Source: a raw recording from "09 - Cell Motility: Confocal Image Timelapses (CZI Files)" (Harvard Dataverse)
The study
Live cells in hydrogels (3D culture inferred) were imaged hourly by confocal z-stack in four sessions, under three conditions: Control, Stiff and CondMed (inferred: untreated, gel stiffening, conditioned medium), with three gels each and three fields per gel. Species, cell type, gel composition, and treatment timing and dose are not stated.

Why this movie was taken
It is one of many fields collected for cell tracking, not chosen for an event. Condition CondMed, gel 3, field 2. Both panels show the same 639 µm field (10x/0.30, 1.07 µm/pixel). Left, grey: constitutive red reporter, maximum projection of 27 planes (nominal step 5.67 µm), so depth is lost. Right: the same signal in red over brightfield, middle plane only, used by the authors to track gel drift. Nine frames 1 h apart span 8 h, labelled hours 37-45 (file clocks suggest about 2 h later; hour 0 undefined). Contrast is fixed within the movie and the brightest parts saturate. Drift is uncorrected: motion shared by the whole field is gel or stage drift, and brightness can change as cells enter or leave the imaged depth. Brightfield objects without red may still carry the reporter.

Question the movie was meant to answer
Do the reporter-labelled cells move or change shape relative to the gel over these hours, and if so how?

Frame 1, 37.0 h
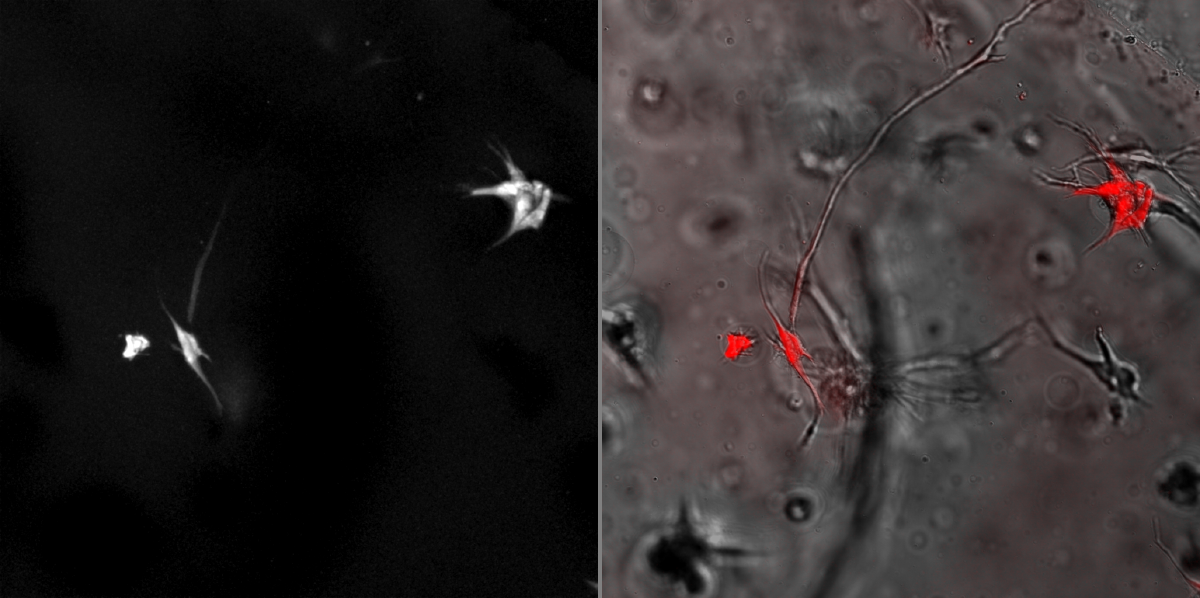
Cells embedded in a hydrogel move by pushing out actin-driven protrusions, gripping the matrix where it offers adhesion sites, and pulling the body and nucleus forward with actomyosin. In other 3D gels, a mesh tighter than the nucleus must first be loosened, often by secreted proteases, so cells can extend long arms for hours without travelling. Here the gel received conditioned medium, presumably carrying factors secreted by other cells that could alter protrusion, contraction or matrix breakdown. The hourly series asks whether cells actually translocate through the gel or only remodel their arms.

By 37 h the cells have already spread to very different degrees. One reporter-bright cell is still compact, about 30 µm across, with short spikes probing its surroundings. Its neighbour is a spindle drawn out at both ends, and a third, near the opposite side of the field, is stellate with several tapering arms, although it could be more than one overlapping cell. Such elongated shapes resemble fibroblast-like cells, but the type is unstated. Brightfield shows a process over 400 µm long running up from beside the spindle, carrying faint reporter near its base; whether it belongs to that cell is unclear. Other processes radiate from a probable cell cluster nearby, so cells with little visible reporter have invaded the gel too. One frame cannot show whether any arm is advancing or retracting.

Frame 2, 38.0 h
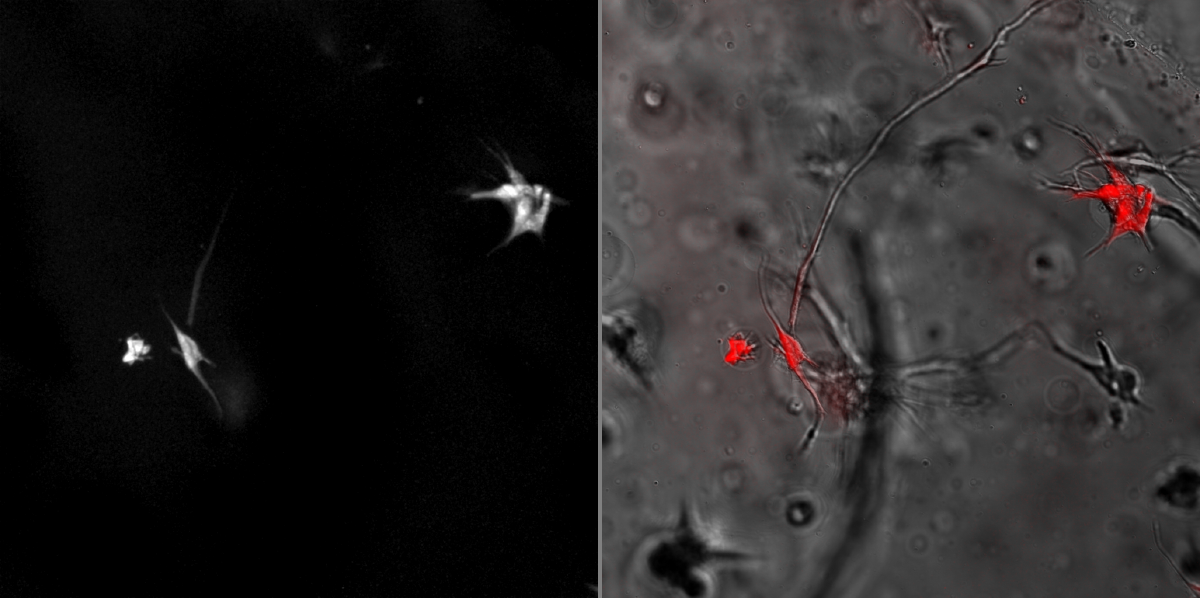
Over this hour the reporter-bright cells remodel their edges but do not travel. The compact cell and the spindle shift only a few micrometres, about as much as nearby landmarks in the gel, so their bodies have kept their places in the matrix.

The stellate cell changes most clearly. Its labelled lower margin, blunt at 37 h, now draws out to a second point roughly 10 µm longer, with a concave edge between it and the older arm. Brightfield already showed a thin process running out from this corner at 37 h, so cytoplasm has probably entered the base of an existing protrusion rather than pushing out a new one. The inward-curved edge could reflect cortical tension strung between the two arms. The compact cell has become more ragged, its spikes carrying more visible reporter, as expected if short protrusions turn over without one becoming a lasting front.

The long process keeps its course, suggesting that it is well anchored or confined in its track. Some unlabelled cells look different mainly because they sit differently in focus, so I would not read their changes as movement.

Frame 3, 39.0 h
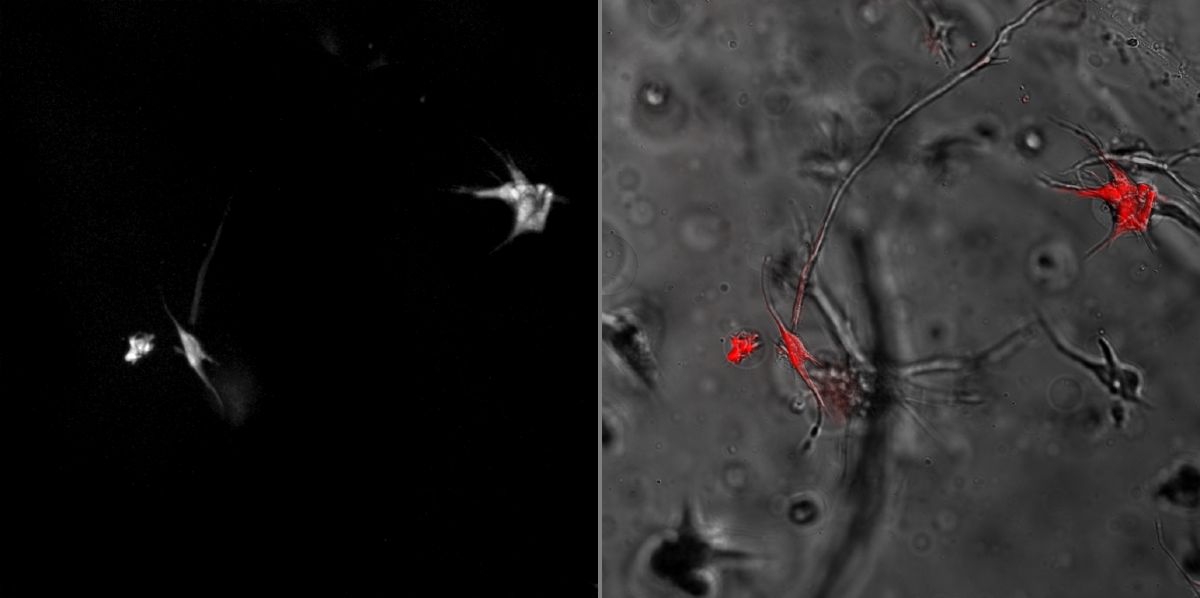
The stellate cell loses visible reporter from the second lower point it had gained by 38 h. Its labelled lower margin is blunt again, yet brightfield still shows the fine process there, and the older arms remain. Cytoplasm has therefore probably drained back into the body while the protrusion itself stayed in place; reporter is dimmer overall, but this point fades more than the body does. The flattened edge weakens my earlier idea of tension between two arms.

The spindle shows reporter farther along its upper arm, but brightfield shows that arm already reached just as far an hour ago, so cytoplasm may have entered an existing arm. The compact cell reshuffles its spikes inside a faint ring roughly 40 µm wide, possibly a gel cavity limiting its spread.

All three bodies shift together by a few micrometres, matching drift, so none has travelled. An unlabelled cell's arm no longer clearly meets the process from the cluster; it may have let go, or focus may have changed.

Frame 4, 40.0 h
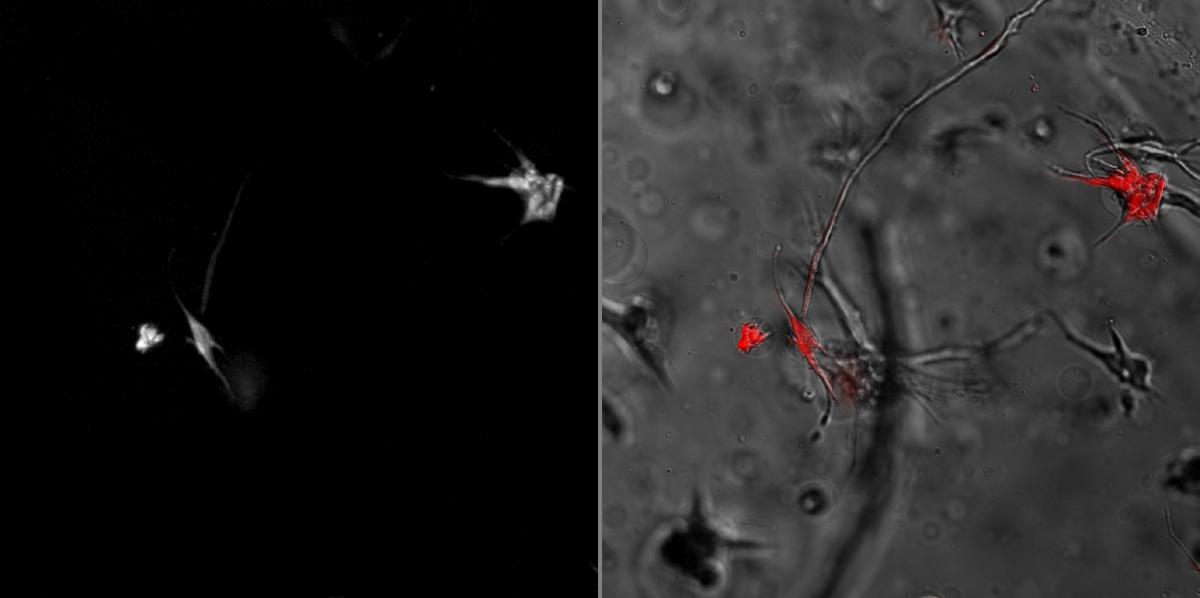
The labelled cells still redistribute their contents without moving through the gel. All three bodies shift about 15 µm, but gel landmarks move the same way and distance, so this is drift.

The stellate cell now shows much fainter reporter in its lower arm, though brightfield still shows the arm itself. Its longest arm instead carries reporter closer to its tip, along a path already visible at 39 h. Cytoplasm has probably thinned in one arm and filled another while both stayed attached, although a depth shift could contribute. The compact cell draws in some spikes and becomes smoother within its ring, probably because cortical contraction briefly outpaces protrusion.

Faint reporter now shows more clearly on the long process's upper stretch as well as near its base, so labelled cytoplasm may occupy much of it, though perhaps from more than one cell.

The unlabelled cell's arm again meets the process from the cluster, so its apparent release at 39 h was probably a focus effect.

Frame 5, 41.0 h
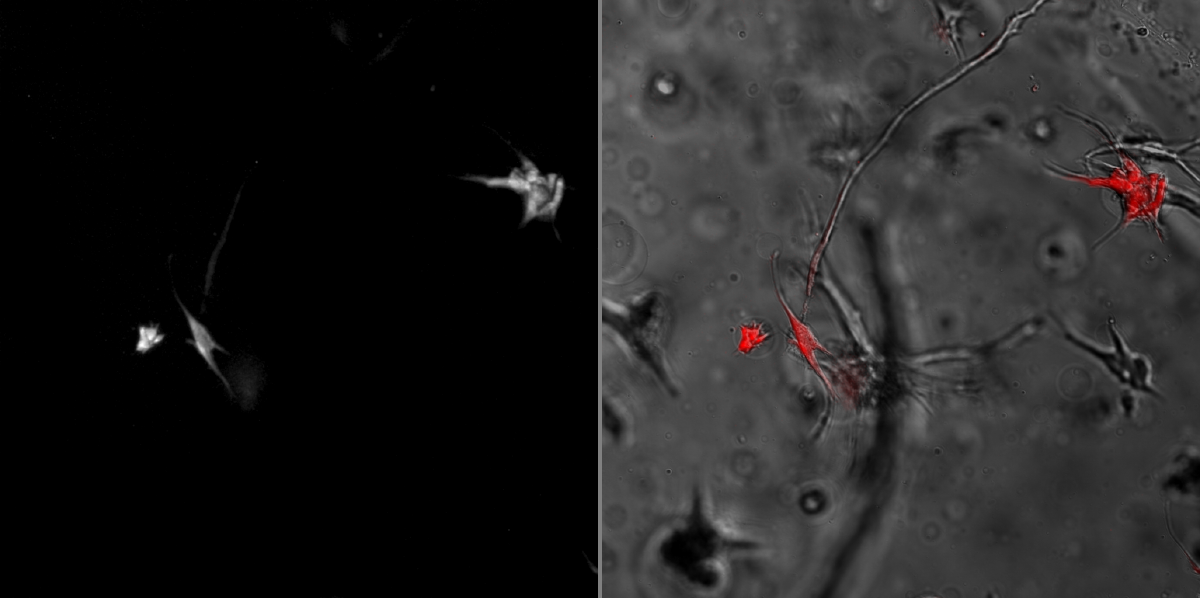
The lower end of the long process is pulling its cytoplasm back from the spindle. At 40 h it carried reporter almost to the spindle's upper shoulder. Now the fuller, labelled part stops roughly 20 µm farther up, leaving a thin, beaded strand. Gel landmarks hardly move, so drift does not explain this, though tilt out of the focal plane could add to it. The end probably contracted while still tethered, as in retraction fibres elsewhere. This makes it more likely that the process belongs to another cell, although a thinning link to the spindle remains possible.

The spindle stays in place but rebalances its arms: faint reporter now reaches close to the tip of the upper arm, even as that tip draws back several micrometres.

The stellate cell sends reporter about 20 µm down its second lower process, the one that filled only at its base at 38 h, while the older lower arm stays empty though brightfield still shows it. Cytoplasm has probably switched from one standing arm to the other. Its longest arm keeps its reporter, and the compact cell changes little.

A cell without visible reporter, on the far side of the compact cell, also pushes an arm several micrometres into the gel, though a sharper focus there exaggerates the gain.

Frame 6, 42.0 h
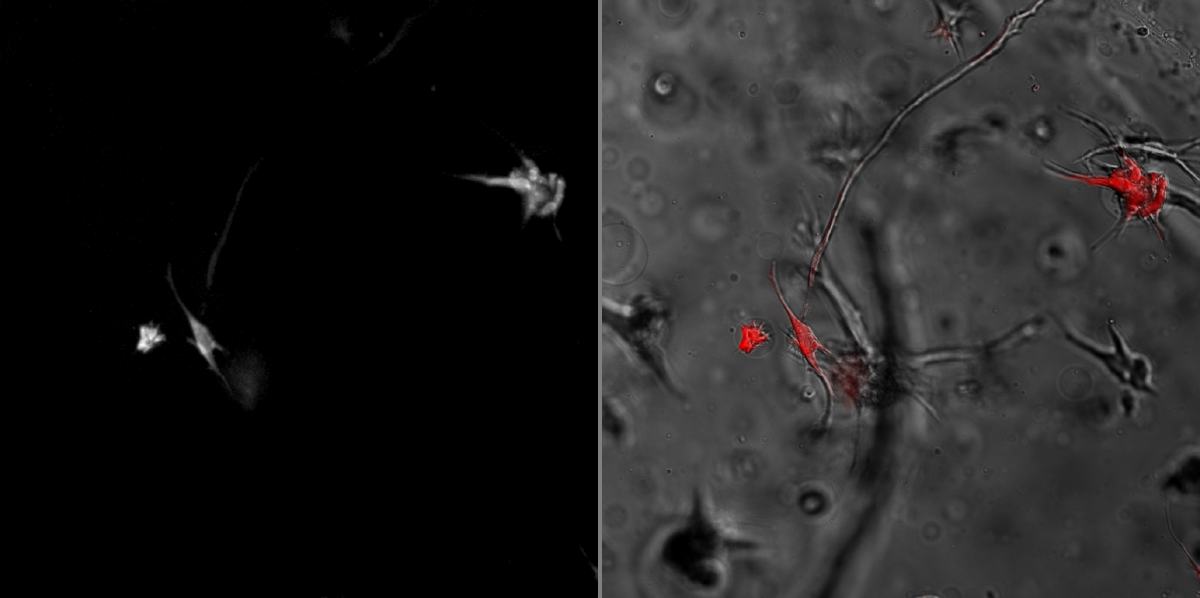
The spindle is now withdrawing its upper arm. The tip draws back about 10 µm toward the body while the small ring just beyond it stays put, so this is true retraction, larger than last hour's. The arm also thickens near its end and carries more reporter there. Reporter nearing the tip at 41 h therefore need not have meant advance: a shortening arm probably packs its cytoplasm into less length after its adhesions slip. The body holds its place to within a few micrometres, so it has not followed this pull.

The long process continues to retreat. Its fuller lower end moves up another 8 µm or so, more slowly than before, while the beaded remnant stays beside the spindle, joined by a finer strand. A tethered end under tension would do this, and the persisting remnant argues against simple tilt.

Other cells are extending at the same time. The unlabelled cell on the far side of the compact cell lengthens its arm by roughly 10 µm, with gel marks beside it staying still and in focus, so this looks like growth into the gel. The stellate cell keeps its second lower process filled and slowly gains reporter along its longest arm; the compact cell reworks its spikes within its ring. No labelled body travels.

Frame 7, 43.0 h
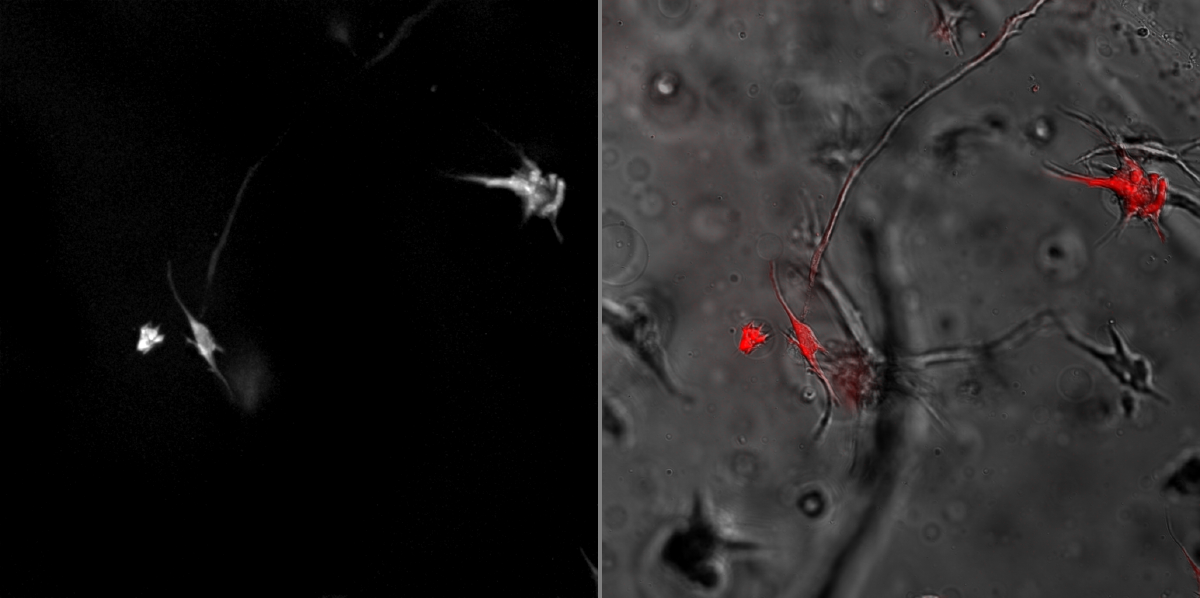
The retractions have paused rather than run to completion. The spindle's upper arm, which lost about 10 µm last hour, now keeps its tip within roughly 2 µm of the same place, and its body and side spikes also hold position. The arm has probably caught on remaining adhesions or reached a new balance with cortical tension, so it looks more like episodic slipping than rear release for travel.

The long process also slows, its fuller lower end moving up only about 3 µm. The beaded remnant now reads as a faint continuous strand reaching the spindle's shoulder, so a physical link remains possible. Reporter shows farther up the process, by more than the general brightening explains; cytoplasm may be shifting away from the retreating end, or more of the upper stretch may lie within the imaged depth.

The stellate cell's second lower process now carries its strongest reporter yet relative to the body, so it has filled steadily for two hours. The unlabelled arm beyond the compact cell advances about another 7 µm. Beyond the cluster, another unlabelled cell seems to extend its lower arm about 10 µm, though that arm had faded an hour ago, so focus may account for part of it. No labelled body translocates.

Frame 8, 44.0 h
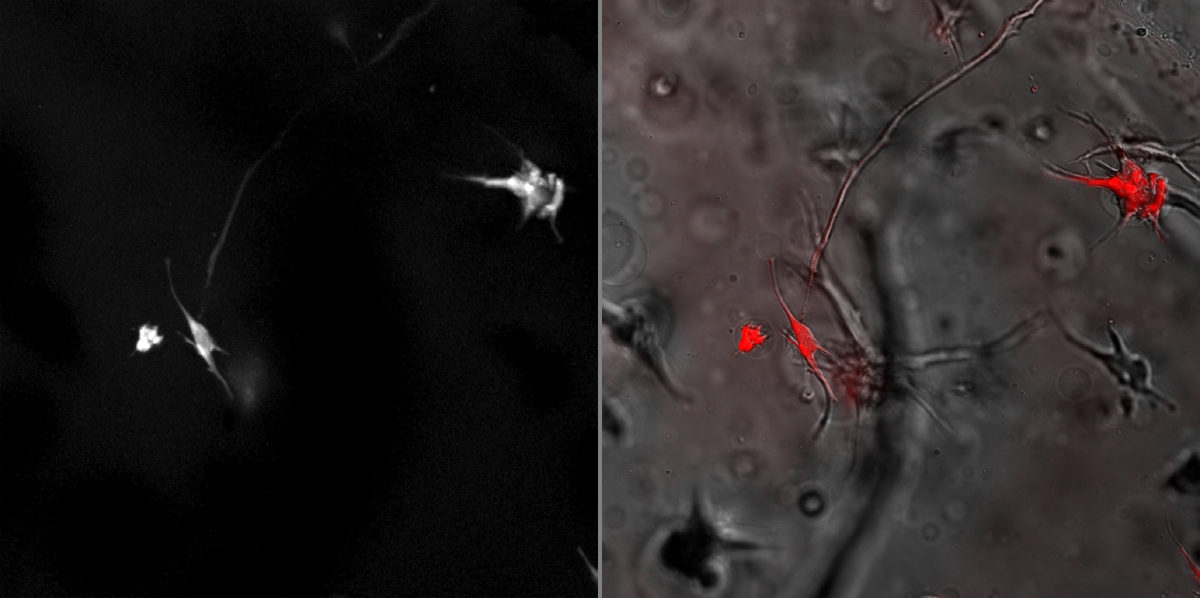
The spindle shifts cytoplasm into its side spikes while its main axis stays anchored. Two opposing spikes each carry visible reporter roughly 5-10 µm farther out, but brightfield showed both spikes already that long at 43 h, so standing protrusions have filled rather than new ones grown; a brighter signal overall also helps reveal their ends. The upper arm ends in a small knob and has not slipped again, which fits my earlier idea that adhesions caught it.

The long process has nearly stopped retreating, though its lower end narrows. Reporter is too dim to follow across part of the strand, but brightfield still shows a continuous thread reaching the spindle's shoulder, so the link suggested at 43 h survives.

The clearest growth is in the unlabelled cell beyond the cluster. Its lower arm lengthens by about 10 µm and a second, shorter process appears beside it, probably actin-driven probing into the gel, while the similar arm beyond the compact cell has stopped advancing.

The stellate cell keeps its second lower process filled and its longest arm holds its reporter to within about 5 µm; a larger loss in the middle plane alone probably reflects depth. The compact cell rearranges short spikes, and no labelled body translocates.

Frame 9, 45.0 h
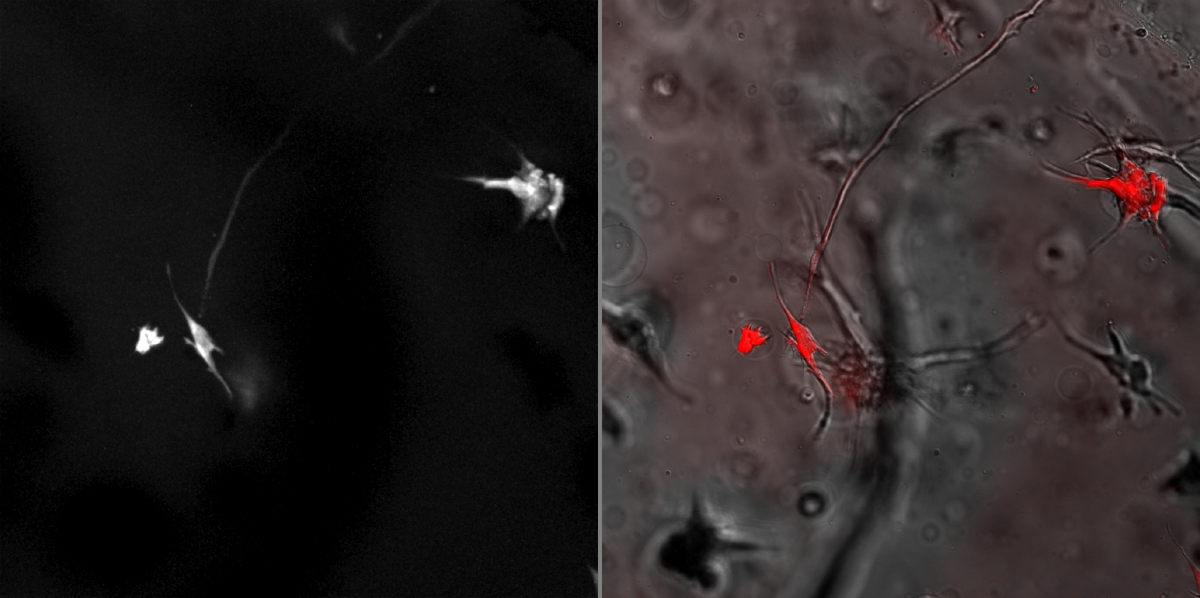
Protrusion continues in some cells while the spindle's spikes empty. Reporter draws back along both side spikes, by about 7 µm toward the compact cell and about 5 µm on the opposite side, and the first now ends in a blunt, brighter tip. Brightfield still shows a thin spike beyond that tip, so cytoplasm has probably drained from a standing spike rather than the spike being reclaimed. The body and lower tip move only a few micrometres, and the upper arm's tip sits slightly closer to the body, at most a small slip.

The stellate cell extends its second lower process by about 8 µm, seen in both reporter and brightfield, so this is true growth. The process dims as it lengthens, perhaps because it thins. Its longest arm stays filled. Beyond the cluster, the unlabelled cell lengthens its lower arm by another 7 µm or so and the newer process beside it by about 10 µm.

The long process's fuller part narrows by about another 5 µm, leaving a row of beads that reaches the spindle's shoulder. Beading fits a thin membrane tether, since tension can bulge retraction fibres elsewhere (PMC11900186), though contact does not prove shared cytoplasm.

Across these eight hours, the labelled cells remodel and redistribute cytoplasm, but none clearly translocates relative to the gel.

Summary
Cells embedded in a gel must couple protrusion to adhesion, contraction and passage of the nucleus before they can travel. Here only the first steps are visible. The three labelled bodies keep their places while their edges and arms change. The stellate cell fills the base of a thin lower process and empties it (38-39 h), drains its older lower arm for good (40 h), then fills the second process (41-43 h) and lengthens it by about 8 µm at 45 h; its longest arm gains reporter until about 43 h and keeps it. The compact cell turns over short spikes within its ring. The spindle withdraws its upper arm, by about 10 µm at 42 h, holds at 43 h, then fills and empties standing side spikes (44-45 h). The long process pulls its fuller lower end away from the spindle from 41 h, slowing later and leaving a thin, beaded strand. Two unlabelled cells meanwhile extend arms. Protrusion seems balanced by contraction and weak or uneven adhesion, though neither was labelled.

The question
Labelled cells change shape but do not clearly move through the gel. Between 37 and 45 h each body shifts about 15 µm, but landmarks near it shift almost equally, mostly between 39 and 40 h, leaving only 2-3 µm that could be measurement error. Shape change is best shown by the spindle's arm at 41-42 h and the stellate cell's lower process at 45 h. The movie answers this partly: lateral travel by these three cells is convincingly absent over eight hours, but projection hides movement in depth, and reporter shifts can mimic arm movement. Reporter also dims everywhere until 42 h and then recovers, as it does in another field of this gel and in a control, so absolute brightness is not a cell response. Three cells in one field cannot show what conditioned medium does.

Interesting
First, the long process leaves a beaded strand reaching the spindle. It could be a retraction fibre, a tether or a cell-cell bridge. I am fairly confident the fuller end retreats, but unsure of the link. Membrane labelling with high-resolution stacks, photobleaching for shared cytoplasm, and laser cutting for tension would test this.

Second, the stellate cell's two lower processes and the spindle's side spikes gain or lose reporter while brightfield shows them persisting. Cytoplasm may move through stable arms, so reporter outlines may mistake flow for growth or retraction. My confidence is moderate because depth shifts could contribute; separate membrane and cytoplasmic markers, in full stacks, would decide.

Third, unlabelled cells extend arms while the spindle's arm retracts or holds. One beyond the compact cell gains about 20 µm between 41 and 43 h, then stops; another beyond the cluster gains about 17 µm between 43 and 45 h and sprouts a second process. Cells may differ in adhesion or local gel resistance. My confidence is moderate because drift is small and nearby gel marks hold still, but an arm can also tilt into focus; labelling every cell and mapping gel strain with beads would test it.

